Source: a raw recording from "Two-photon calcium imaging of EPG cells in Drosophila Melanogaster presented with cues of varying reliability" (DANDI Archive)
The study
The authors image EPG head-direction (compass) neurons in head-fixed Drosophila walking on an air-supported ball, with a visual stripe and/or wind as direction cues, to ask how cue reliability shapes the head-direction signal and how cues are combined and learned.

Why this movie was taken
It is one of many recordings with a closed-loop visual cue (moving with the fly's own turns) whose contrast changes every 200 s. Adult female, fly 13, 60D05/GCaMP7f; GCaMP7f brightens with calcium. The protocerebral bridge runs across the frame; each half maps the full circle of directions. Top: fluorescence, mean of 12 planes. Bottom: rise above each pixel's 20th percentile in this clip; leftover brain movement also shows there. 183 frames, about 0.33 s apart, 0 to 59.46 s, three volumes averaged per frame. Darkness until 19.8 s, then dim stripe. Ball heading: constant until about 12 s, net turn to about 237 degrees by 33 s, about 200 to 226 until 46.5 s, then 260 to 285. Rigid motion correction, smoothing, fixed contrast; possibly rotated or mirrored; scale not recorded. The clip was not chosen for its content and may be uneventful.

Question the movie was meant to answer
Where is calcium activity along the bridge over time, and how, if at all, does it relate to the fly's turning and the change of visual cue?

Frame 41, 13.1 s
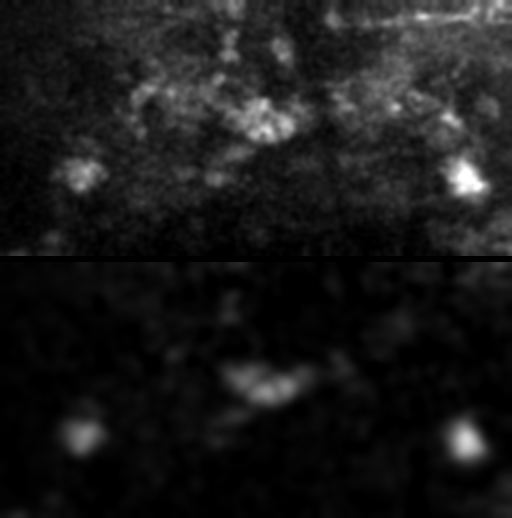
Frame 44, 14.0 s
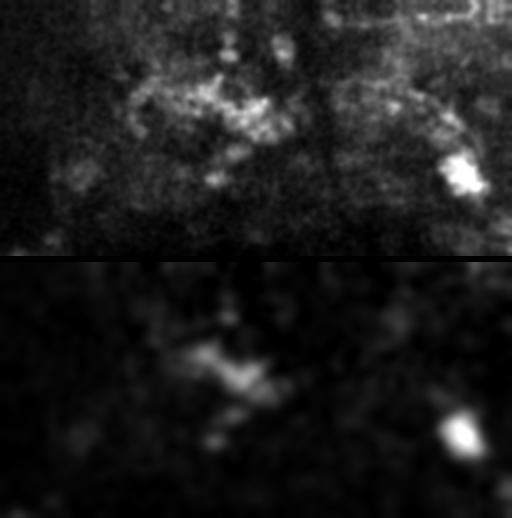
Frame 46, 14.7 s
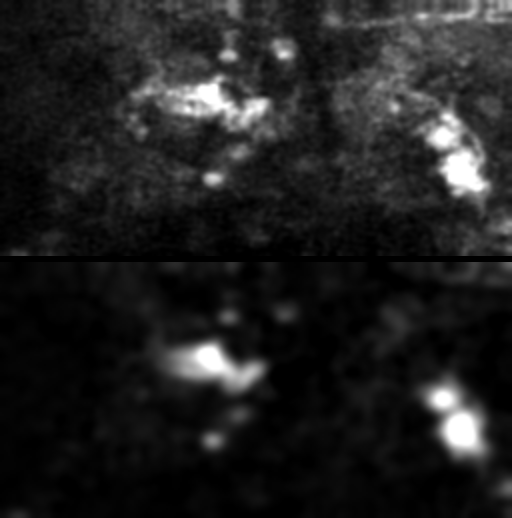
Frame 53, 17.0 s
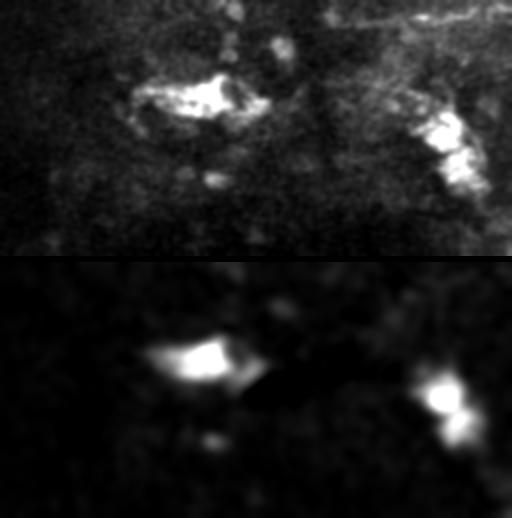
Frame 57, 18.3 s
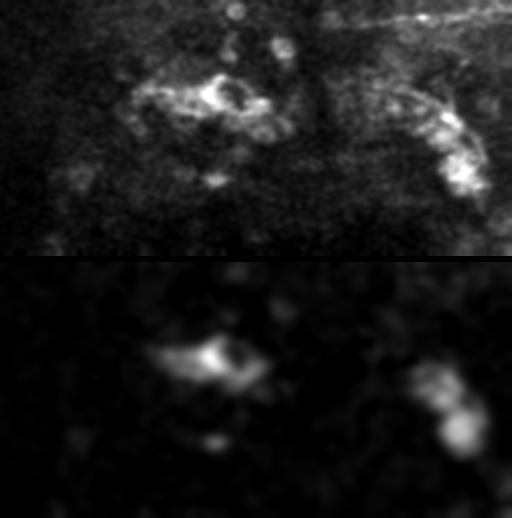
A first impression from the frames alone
The bump travels about 1.5 circles while the fly turns about three quarters of a circle, in the right direction and with good timing. Seen: the resting pattern of 0-12 s (outer end of one half plus midline glomeruli) returns at about 33-39 s, and the 17-22 s pattern returns at 50-59 s. Each return follows a complete matched passage through both halves, while recorded heading changed by only about 175-237 degrees. Established: path integration in darkness can have a gain different from 1, but a visible cue should constrain it. Inference: rotational drive into the ring is set too strong, or ball and bridge scales differ. Because it rests on whole patterns returning, it does not depend on assumed glomerulus widths.

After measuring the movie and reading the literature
Fly's compass out-runs its turning on the ball
Over one minute, one fly's internal compass signal went round about 1.3 to 1.45 circles while the ball recorded only three quarters of a circle of turning, in uneven bursts rather than by a uniformly over-strong turning signal; whether the brain or the ball measurement caused the mismatch is untested.

What could not be tested comes first: the ball calibration, full-rate yaw, stripe position and this fly's other blocks are unavailable. So the mismatch between compass and ball is seen, and its cause is inferred.

A fly keeps its sense of direction as a bump of activity among EPG compass neurons, copied in each half of the protocerebral bridge. The first reader saw the bump travel about one and a half circles while the ball recorded three quarters, and proposed an over-strong rotational drive.

The observation holds. Both copies travel together. The resting pattern of 0-12 s recurs at 34-39 s (r 0.88-0.98) and the 15-18 s pattern at 50-58 s (r 0.95-0.98). By then the bump has moved 477-521 degrees for about 271 of heading, 1.3-1.45 circles; the level slope is 1.7-1.8. Synthetic bumps of gain 1 passed through the same glomeruli give slopes near 1 and no pattern return. Plane averaging and clip baselines shift spacing within a cycle but cannot make whole patterns recur in both halves.

The interpretation holds only in part. Excess comes in bursts: 12-15 s in darkness, 24-27 and 39-45 s under the dim stripe, when recorded turning was small; two larger turns under the stripe (19.5-24, 46.5-51 s) had ratios about 0.9-1.3. In 400 simulations a constant gain of 1.75, even with uneven glomeruli, was as favourable to drift as the data in at most 0.3% of runs. Against my own reading, a steady drift with gain 1 also misfits: it underpredicts 12-15 s and overpredicts movement at unchanged heading, and forward 3-s steps still average 1.4-1.5. I conclude episodic slip, possibly with a gain moderately above 1. Leakage of other ball rotations into yaw would look alike. A single reset at stripe onset fits worst.

Net overshoot is clear in 1 of 5 other movies, fly 14. Fly 7 tracks at 1.03-1.08, fly 4 undershoots in darkness, and flies 8 and 15 do not overshoot. Fly 7 shows the method recovers unit gain, but cannot calibrate the ball, since its stripe is yoked to it. Weak backward tracking, which I first thought special, also appears in flies 7 and 14.

The expectation that a visible cue must constrain the bump is too strong: the source reports dim-cue accuracy of 0.80 in one fly and 0.14 in another, and low accuracy in darkness. It gives no bump-on-heading slope in the passages read. Noorman 2024, the nearest opened paper, already notes fly-to-fly variability in integration gain, and Turner-Evans 2017 notes drift in darkness. This is one well-measured example of a known imperfection.

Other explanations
(1) Uniform gain about 1.75 (first reader's 'drive too strong'): fits levels (r 0.98-0.99) but is rejected by the simulation test under the noise assumed there. About 7%. A gain moderately above 1 plus slip is not excluded.
(2) Ball tracker error in this fly (under-reading, or pitch/roll leaking into yaw): untested. A pure scale error predicts a uniform ratio and is rejected with (1); leakage during walking would give uneven excess and is NOT excluded. Dark ratios of 0.8-0.9 in fly 4 and 1.3-1.5 in fly 14 disfavour a rig-wide scale. Fly 7 near 1 does not test the ball, because a bump locked to a yoked stripe gives 1 at any scale. About 20%.
(3) One reset when the stripe appears at 19.8 s: one offset step fits worst (rmse 39 vs 28 deg), best at 33 s, and excess already exists at 12-15 s in darkness. About 5% as sole cause; partial pull by the stripe is untested because stripe azimuth is not given.
(4) Glomerulus-width or baseline artefact: excluded as whole cause; about 3%.
(5) Direction-asymmetric integration: 4 overlapping backward steps only (ratio -0.42 to 0.08). Minority-direction steps are also weak in flies 14 (0.07-0.41) and 7 (0.14-0.21), and fly 7's overall ratio is 1.03, so much of this is likely sampling of small reversals. About 5%.

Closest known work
Nearest opened: PMC11537979 (Noorman et al. 2024). EPG bump in flies walking in darkness; regresses bump on turning velocity 'to account for fly-to-fly variability in the gain of angular integration, as observed in previous studies', left and right separately, and links part of integration variability to fly-on-ball limits. Same: variable gain, EPG, ball. Differs: ellipsoid body, darkness only, 10 Hz velocities. Left as new here: only a worked single-fly example spanning darkness and a dim stripe, with uneven excess.
PMC5440168 (Turner-Evans et al. 2017, opened by passages): bump follows heading in darkness 'albeit with some drift', plus larger low-frequency shifts; plots slopes of bump change on heading change; large bump moves on small turns when P-EN output is reduced. Differs: genotype/temperature manipulation.
PMC9286743 (opened by passages): cites dark bump-heading correlations 0.3-0.95 across flies from Seelig & Jayaraman 2015.
PMC4704792 (Seelig & Jayaraman 2015): not in the open collection, known only through the above.
PMC10060160 (mouse HD drift): abstract only.
PMC12321575: source, opened.

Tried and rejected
Constant gain 1.75 rejected by simulation; gain 1 plus steady 4.9 deg/s drift partly rejected by simulation. One offset step rejected; two steps (15 and 37.5 s) give rmse 24 vs 28 deg for constant gain, with break times freely chosen. Arc-length Fourier phase with four periods: same winding, total 480-518 at 58.5 s. PCA ring angle: same in this fly, but slips in flies 4 and 8. Step slopes at 1.5 s attenuated by coarse heading. One-directional integration, offered in my first draft, is weakened by fly 7 and fly 14. Searches on asymmetric drift and gain recalibration gave no closer match.

